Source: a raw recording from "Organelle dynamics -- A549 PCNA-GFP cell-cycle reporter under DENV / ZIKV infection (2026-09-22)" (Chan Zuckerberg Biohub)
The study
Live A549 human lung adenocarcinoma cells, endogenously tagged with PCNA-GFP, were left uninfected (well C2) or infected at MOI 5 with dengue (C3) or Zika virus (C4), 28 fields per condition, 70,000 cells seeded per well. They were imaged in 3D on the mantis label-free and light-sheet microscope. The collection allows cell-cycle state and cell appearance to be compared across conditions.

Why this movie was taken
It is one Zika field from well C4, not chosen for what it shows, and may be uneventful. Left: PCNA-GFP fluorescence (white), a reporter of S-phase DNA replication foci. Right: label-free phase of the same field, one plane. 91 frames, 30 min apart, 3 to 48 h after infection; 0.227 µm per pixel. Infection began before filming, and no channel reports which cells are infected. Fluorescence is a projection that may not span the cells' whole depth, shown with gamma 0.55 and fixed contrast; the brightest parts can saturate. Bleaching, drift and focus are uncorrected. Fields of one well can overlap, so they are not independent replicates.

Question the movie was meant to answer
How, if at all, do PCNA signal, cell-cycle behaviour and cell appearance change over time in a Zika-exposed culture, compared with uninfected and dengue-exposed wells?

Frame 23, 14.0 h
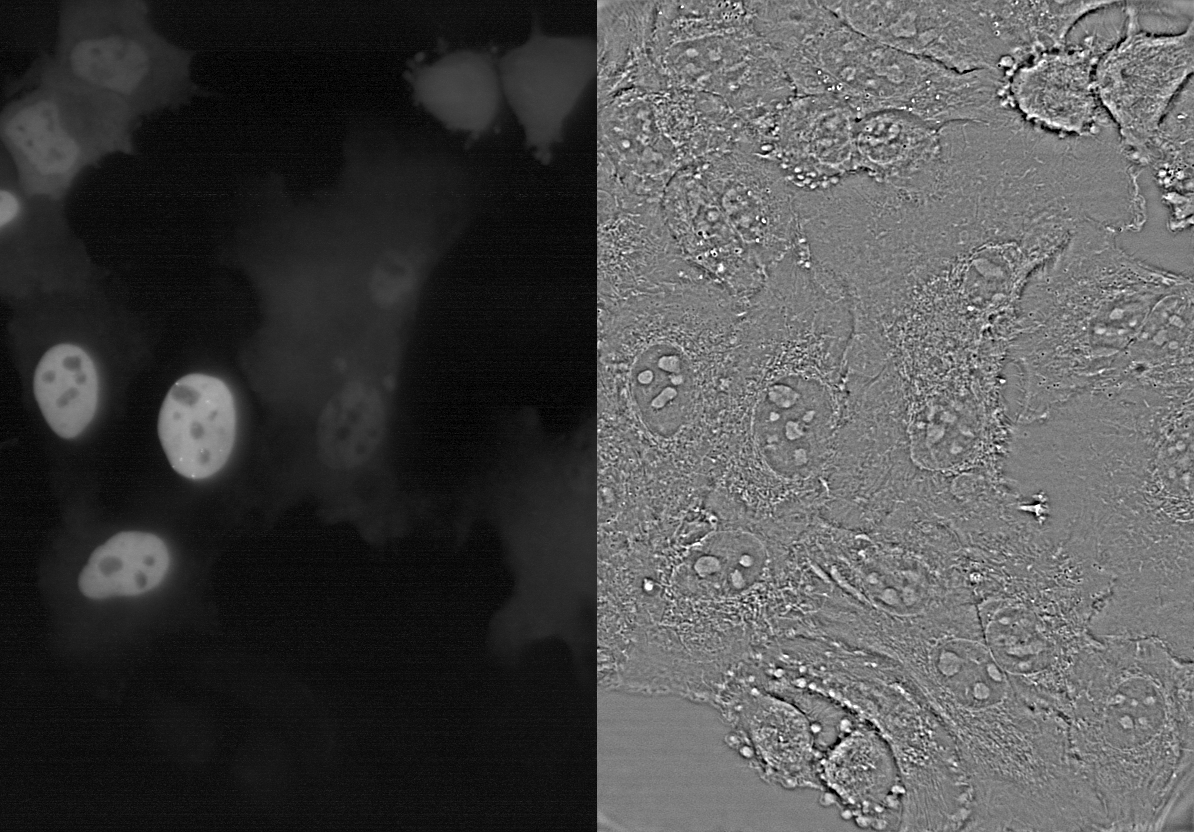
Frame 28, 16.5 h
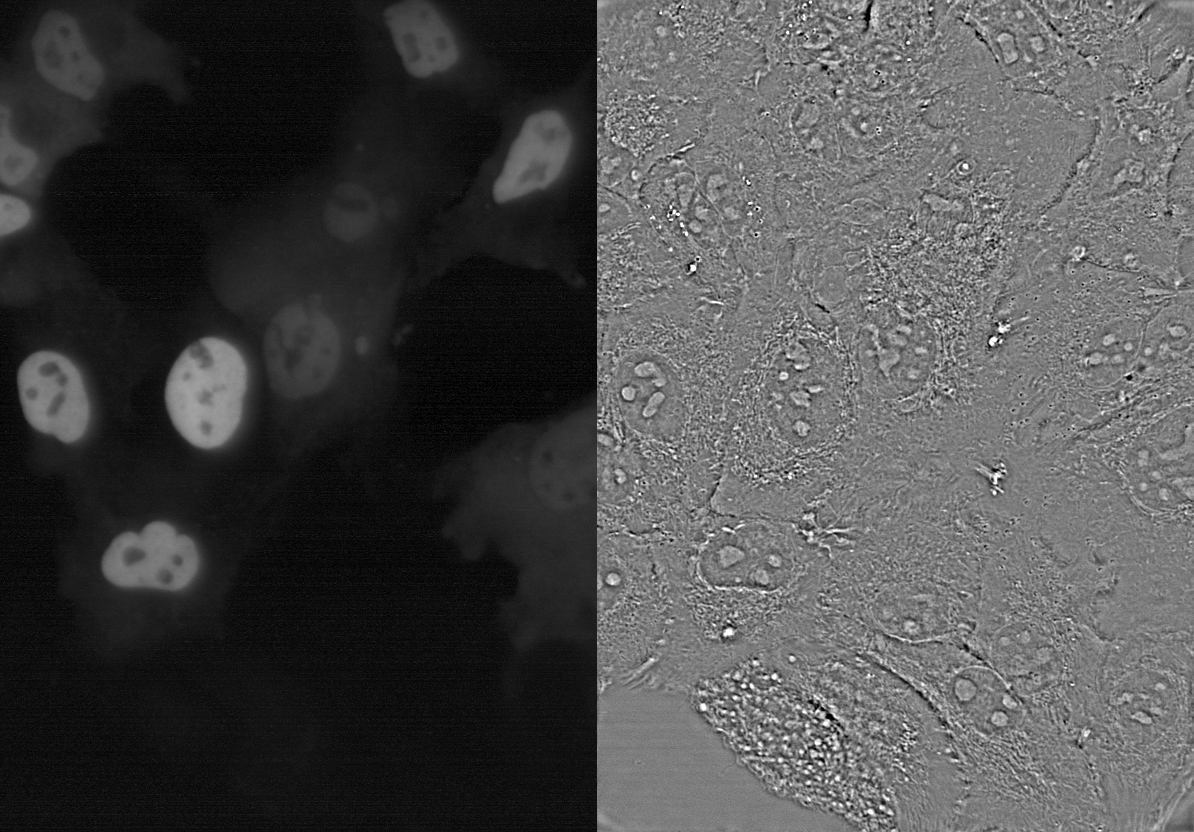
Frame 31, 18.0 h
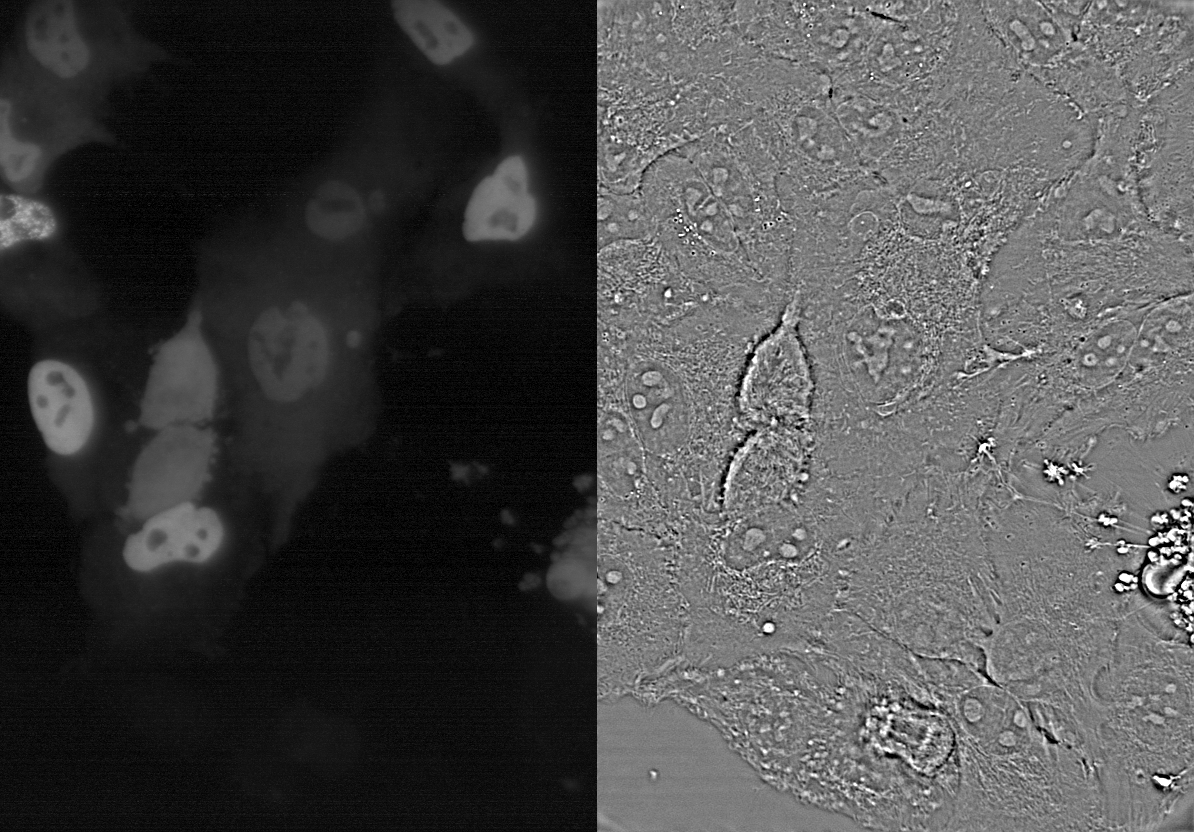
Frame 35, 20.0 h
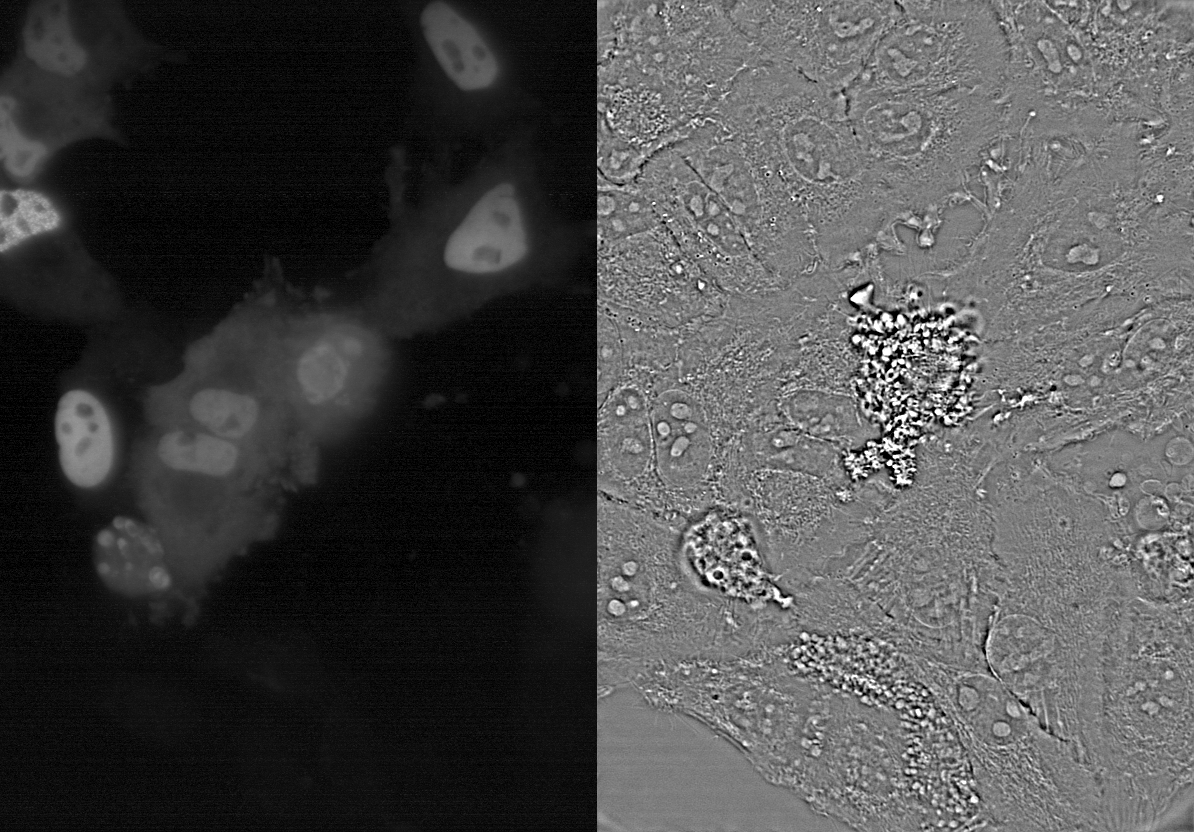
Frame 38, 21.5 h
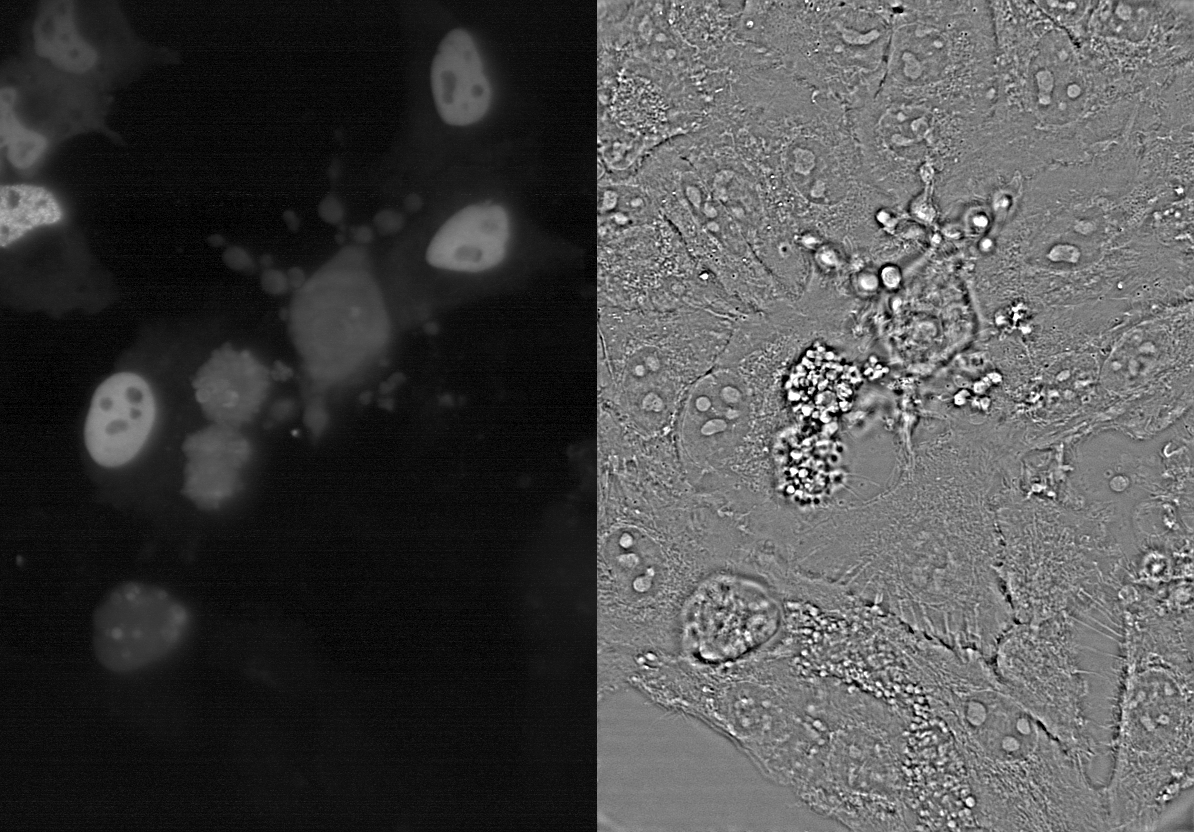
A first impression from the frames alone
Fate follows family: sisters die together or survive together with the same nuclear defect. Seen: the small cell's two daughters bleb together at about 20.5 h and lose their rims at 25.0 and 25.5 h; the kidney cell's daughters bleb at 33.5 and 34.0 h; the giant cell's lobes collapse at about 18 and 19.5 h; both daughters of the elongated cell herniate their nuclei and are still present at 47.5 h. Times differ widely between families but little within them. Established in other work: sister cells often share apoptosis timing through inherited protein levels. Inference: here the shared quantity could also be viral load or replication organelles partitioned at division. Shared neighbourhood is the main alternative, as sisters remain close.

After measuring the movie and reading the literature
Sister cells do not reliably die together
In this one Zika-exposed field two pairs of sister cells, and the two halves of one giant cell, died within 1.5 hours of each other, but some unrelated neighbours died just as close together, and in four other infected fields all six sister pairs traced to a death died about 6 or more hours apart or had a survivor.

The first reader proposed that in a Zika-exposed A549 field fate follows family. The test this needs, sisters against equally close unrelated cells across all fields, could not be run in full; what could be compared goes against a general rule.

The events in the main movie are largely real. The small cell's daughters both bleb at 20.5 h. The kidney cell's daughters bleb at 33.5 and 34.0 h, with abrupt steps in local phase contrast. The giant cell's two lobes collapse at 18.0 and 19.5 h, though one lobe holds two nuclei, so this is not a simple sister pair. The elongated cell's daughters survive while in view; one leaves the field just before the end.

But a cell of no filmed relation dies at 19.0 h, the neighbouring giant lobe at 19.5 h and the small daughters at 20.5 h. Another unrelated cell dies at 32.5 h, an hour before the first kidney daughter. So some unrelated neighbours are as synchronous as sisters, although one adjacent cell lived to 36 h. The shared nuclear defect is loose too: the elongated daughters' nuclei herniate 4 to 8 h apart, and misshapen nuclei occur in unrelated cells in two other Zika fields and in the uninfected field.

The pattern does not repeat. In three other Zika fields and one dengue field I traced eight divisions. Two had no death; in the other six, six of six were discordant: 11.5 h; about 6 h; at least 18.5 h; at least 7 h; and, in dengue, at least 12 h and 25 h. The two dengue pairings are less secure because the divisions were adjacent. In the 11.5 h case the sisters had matching replication patterns and similarly deformed nuclei.

My reading is locally clustered deaths plus small numbers. Two things count against it: three of three groups here against none of six elsewhere is an uneven split, and pairs elsewhere mostly died longer after division, so a fading sister correlation is possible. Such correlation is reported for vincristine-treated leukaemia cells (PMC6303304) and, as death modality, for toxin-treated A549 cells (PMC6039982). Inherited viral load is untested: no channel reports infection. The dataset has no paper, and I found none on sister fates under Zika or dengue.

Limits: tracing by eye, not exhaustive; two infected wells; projection can make overlapping nuclei look lobed, and survival beside debris rests on nuclear shape. The archive's lineage tracks would allow a proper test.

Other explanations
1. Inherited host-protein or mitochondrial state makes sisters die together, fading with time since division. FOR: known for drugs and a toxin (PMC6303304, PMC6039982); 3 of 3 groups here within 1.5 h; the most synchronous pair had divided 2.5 h earlier. AGAINST: 6 of 6 pairs elsewhere discordant, and unrelated cells equally close in time here. About 25% as a real contributor here.

2. Shared viral load or replication organelles partitioned at division. FOR: the kidney daughters both have nuclei curved round a dark perinuclear zone. AGAINST: no infection reporter, so untestable here; sisters with similar deformed nuclei died 11.5 h apart in other2. About 5%.

3. Spread or mechanical pull from a dying neighbour, one possible cause of the local clustering. FOR: a run of deaths f33 to f36 in touching cells. AGAINST: one adjacent cell survived to f67 and the elongated daughters survived beside the remains. Not separable from coincidence.

4. Imaging artefact. The blebbing is seen in both fluorescence and the single-plane phase image, and phase SD steps abruptly in one sister while the other is flat; rejected for the deaths. The projection can, however, stack overlapping cells and make a nucleus look lobed or touching, so nuclear shape and some survival calls beside debris are weaker. About 5% that this changes the conclusion.

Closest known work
Nearest opened: PMC6303304 (passages): leukaemia cells under vincristine; sister time-to-death strongly correlated. Same: the timing claim. Differs: a drug, isolated trenches, far more cells.
- PMC6039982 (opened, passages): A549 cells under yessotoxin; sister cells tend to die by similar modality. Same cell line and idea. Differs: a toxin, and modality rather than timing.
- PMC7381349 (opened, passages): organelle remodelling in Zika-infected cells; the passages read do not report sister fates.
- PMC5785974 (abstract opening only): mitochondrial content sets TRAIL death time in HeLa.
- PMC13288479 (abstract opening only): Zika and West Nile vesicles cluster on one side of the nucleus, including in A549.
- PMC7349056 (abstract opening only): Zika sensing and virus-induced cell death in A549.
Left as new: only the virus setting, and the family effect did not hold there. No paper on sister fate under Zika or dengue was found in checks.

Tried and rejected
- Not run: distance-matched permutation of sisters against unrelated cells (too few, dependent pairs), and any viral-load test (no reporter).
- Whole-frame intensity and frame-difference check: no repeated or spliced frames at the sampled frames; falling fluorescence does not affect morphological death calls.
- Phase-SD death detector: finds the visible kidney-daughter deaths, but overlapping debris raises it later in other2, other5 and other9, so it was not used alone for survival.
- Cells visible only in phase were not lineage-traced.
- One pair in other3 (f18 division) left the field and was not scored.
- field_C_4_0061 and two control fields were not opened (five-movie limit).

